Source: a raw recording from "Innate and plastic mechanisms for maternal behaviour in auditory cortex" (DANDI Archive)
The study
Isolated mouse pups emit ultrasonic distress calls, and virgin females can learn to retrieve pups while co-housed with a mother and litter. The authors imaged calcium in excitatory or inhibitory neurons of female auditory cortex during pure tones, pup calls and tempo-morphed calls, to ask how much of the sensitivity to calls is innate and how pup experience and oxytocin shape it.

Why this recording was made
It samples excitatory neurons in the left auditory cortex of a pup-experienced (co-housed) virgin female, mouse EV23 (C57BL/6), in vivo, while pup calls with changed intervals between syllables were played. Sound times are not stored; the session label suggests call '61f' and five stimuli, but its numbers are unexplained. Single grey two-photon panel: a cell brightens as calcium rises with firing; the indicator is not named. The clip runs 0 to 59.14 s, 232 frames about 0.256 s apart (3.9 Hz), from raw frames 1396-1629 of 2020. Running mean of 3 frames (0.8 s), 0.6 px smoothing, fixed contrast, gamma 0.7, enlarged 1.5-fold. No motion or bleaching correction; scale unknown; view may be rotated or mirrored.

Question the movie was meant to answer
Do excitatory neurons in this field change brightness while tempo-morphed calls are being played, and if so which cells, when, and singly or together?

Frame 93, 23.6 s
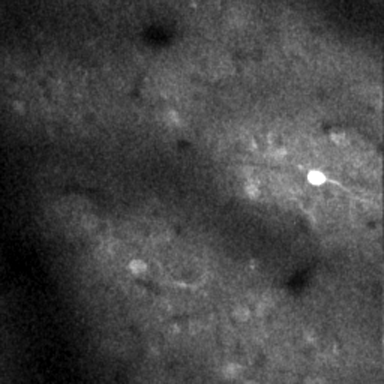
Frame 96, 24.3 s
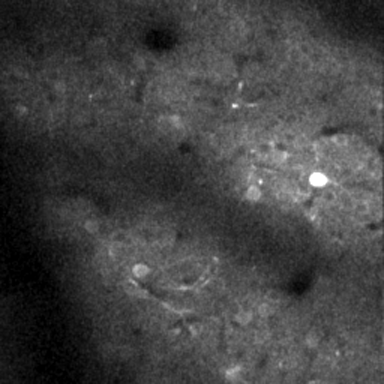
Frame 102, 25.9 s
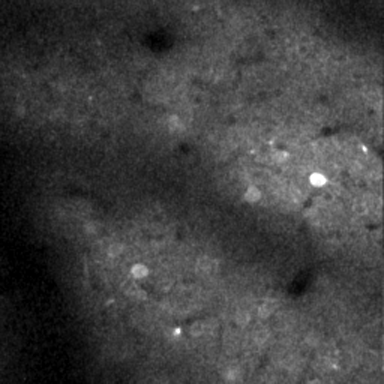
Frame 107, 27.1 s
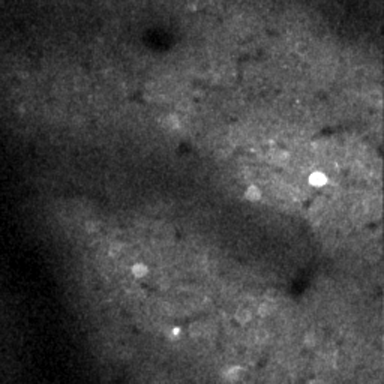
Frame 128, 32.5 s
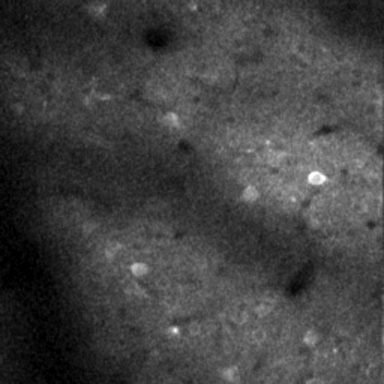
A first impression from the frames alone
One neuron changes from a small isolated transient to a roughly 16 s elevated state with repeated reloading. Seen: early on, this cell gives one modest transient near 2.0 s. From 23.3 s it clips, then refills near 27, 31 and 35.6 s before falling to a pale ring by 39.4 s, and it enters another long high episode from 52.2 s. The renewed peaks are about 3.5 to 5 s apart. Other cells here decay with time constants of one to two seconds. Inference: repeated bursts on incomplete clearance, from recurrent or stimulus drive, a persistent firing state, or abnormal calcium handling. The return to a ring with a dark nucleus argues against permanent nuclear filling or a dying cell.

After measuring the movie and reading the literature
One neuron's long glow is repeated bursts
A neuron in a mouse's hearing cortex that seemed stuck "on" for about 16 seconds appears to have been hit by several strong bursts of activity, most of them alongside a brightening of the surrounding tissue, with its glow fading at its own usual speed after the later ones; what drove the bursts is not known.

What cannot be tested comes first: the recording has no sound times, behaviour or spikes, so what drives this neuron is unknown.

The neuron does what the first reader described. After one modest transient at 2.0 s it is quiet for twenty seconds. At 23.3 s it jumps past the display ceiling within two frames, with its dendrite filling. It re-rises at 27, 31, 34.6 and 35.8 s, sinks to baseline by 42 s, and starts again at 52.2 s. Three of the four re-rises leave troughs that are unclipped or nearly so. The one at 27 s is seen only through the clipped area and a fit to unclipped pixels.

Decay is the main evidence. After the isolated transient it takes 2.0 s, and after the later bursts 1.7 to 2.0 s. That is slower than most of 26 regions in this movie (median 1.0 s), but it is the cell's own speed and does not worsen late in the episode. Successive bursts arriving before the last has cleared will keep such a cell bright. Against a pure sum, the first seconds of both episodes fade more slowly (4.4 and 3.7 s), so some firing probably continued.

Most bursts coincide with a brightening of the distant neuropil: 5 of 8 do, 3 do not, and 3 of 9 neuropil peaks bring no burst. The link is better than shifted data (zero lag p 0.019 with the clipped trace, 0.005 de-clipped) but marginal, p 0.053, when the best lag is chosen on the clipped trace. Up to 10 of 32 regions join.

Both episodes begin at the two largest tissue displacements, which suggests movement or arousal. But in the other four movies only 1 of 5 long runs begins so, so movement stays a guess. Motion is unlikely to create the signal: a neighbour does not follow, and there is no loss of image match at 27 s. The match does fall at both onsets and slightly at 31 and 36 s, so amplitudes there may be altered.

Long runs are not unusual. Each of four other movies, three mice in all with this one, has at least one region above 30% of its maximum for over 10 s (7 of 136 regions in all), one during pure tones; this cell's run is the longest. The other two movies of this mouse show another field.

The source paper could not be opened. The nearest paper that I opened reports 6.3% of auditory cortex excitatory neurons modulated by spontaneous twitches (PMC13326863); another reports about 5% of cells with large bursts to a learned sound (PMC7459331). What is left is one striking example of ordinary burst summation.

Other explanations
1. Sound-evoked bursts to morphed calls. FOR: field-wide rises; calls can trigger movement. AGAINST: no clear period (weak bumps at 6.4 and 13.3 s), 20 s with little response. Untested without sound times. 0.35 as main drive; may coexist with movement.
2. Persistent firing state. FOR: slow first seconds (tau 4.4 and 3.7 s), longest run of 136, slower decay than most neighbours, 3 of 8 bursts without a neuropil peak. AGAINST: deep unclipped troughs; late decays equal the isolated one. 0.15.
3. Abnormal calcium clearance. FOR: decays more slowly than most of 26 neighbours (about 2.0 against a median of 1.0 s). AGAINST: the same before and in late decays; full return to base, with a dark centre (643 against rim 1183 at 42 s). Cannot explain re-rises. 0.05.
4. Focus or motion. FOR: 5 px shift at 23 s relaxing over the episode; image match falls at both onsets (0.78 and 0.75 against 0.86) and slightly at the refills of 31 and 36 s (0.847 and 0.826 against 0.86), a vessel ratio also changes (0.25 to 0.37 at 53 s), a check. The match is thus not steady through the refills. AGAINST: no fall at 27 s; dendrite fills; a non-bursting neighbour varies between 1655 and 2333 without following. 0.04 as sole cause; it may alter onset amplitudes.
5. Saturation: makes flat tops, not re-rises from unclipped troughs.
6. Epileptiform events. AGAINST: seconds-long rises, and at most 10 of 32 regions join. 0.03.

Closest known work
Nearest opened: PMC13326863: two-photon imaging of CaMKII excitatory neurons in mouse auditory cortex; 6.3% (399 of 6,359) modulated by spontaneous whisking twitches, many responding differently to sound-triggered whisking. Same: a small subset of this cell class active with movement or arousal. Differs: behaviour measured, no pup calls; the passages read do not describe one cell reloading for 16 s. Left over: only that one example, with its drive unknown.
PMC7459331 (opened): about 5% of layer 2/3 auditory cortex neurons fire bursts of 50-120 Hz for 100-200 ms to a trained sound, with cell-attached proof. Same: rare large bursts in auditory cortex. Differs: locked to single brief sounds.
PMC10499203 (abstract in a check, not opened): auditory cortex ensembles encode sound and locomotion speed.
PMC9534770 (abstract in a check, not opened): evoked and ongoing assemblies differ in the awake state.
PMC4751617 (abstract in a check, not opened): minutes-long sound-evoked afterdischarge, in the midbrain.
PMC5604087 (abstract in a check, not opened): epileptiform events in GCaMP6 lines; poor match.

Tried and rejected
- First registration locked to static shading and missed a 5 px shift; replaced in a check. A check's image-match loss (0.19) was mostly this error, and its soma trace used a wrong centre.
- My earlier statements that the cell's decay is in the usual range of neighbours, and that image match is steady during refills, did not hold and are withdrawn.
- Movement as a general trigger of long runs: only 1 of 5 in other movies (2 of 7 in all, this cell included) starts at a top displacement.
- Derivative correlation p of 0.01 in a check was not corrected for choosing the lag; corrected in a check.
- Five hand-picked neuropil windows (73% of drive in 23% of time): post hoc, not used as a test.
- Fixed sound period: weak and inconsistent.
- Slow exponential without renewed rises (the finding's own refutation): rejected.
- Processing: the 3-frame mean does not change tau (1.9 in, 1.9 out) but blurs onsets by about one frame, so one-frame leads are not trusted. Clipping could inflate time above 30% of maximum, here and in the clipped cells of other movies. The clip is 232 of 2020 raw frames and cuts the second episode, so rarity over the session is unknown. None of these makes re-rises.

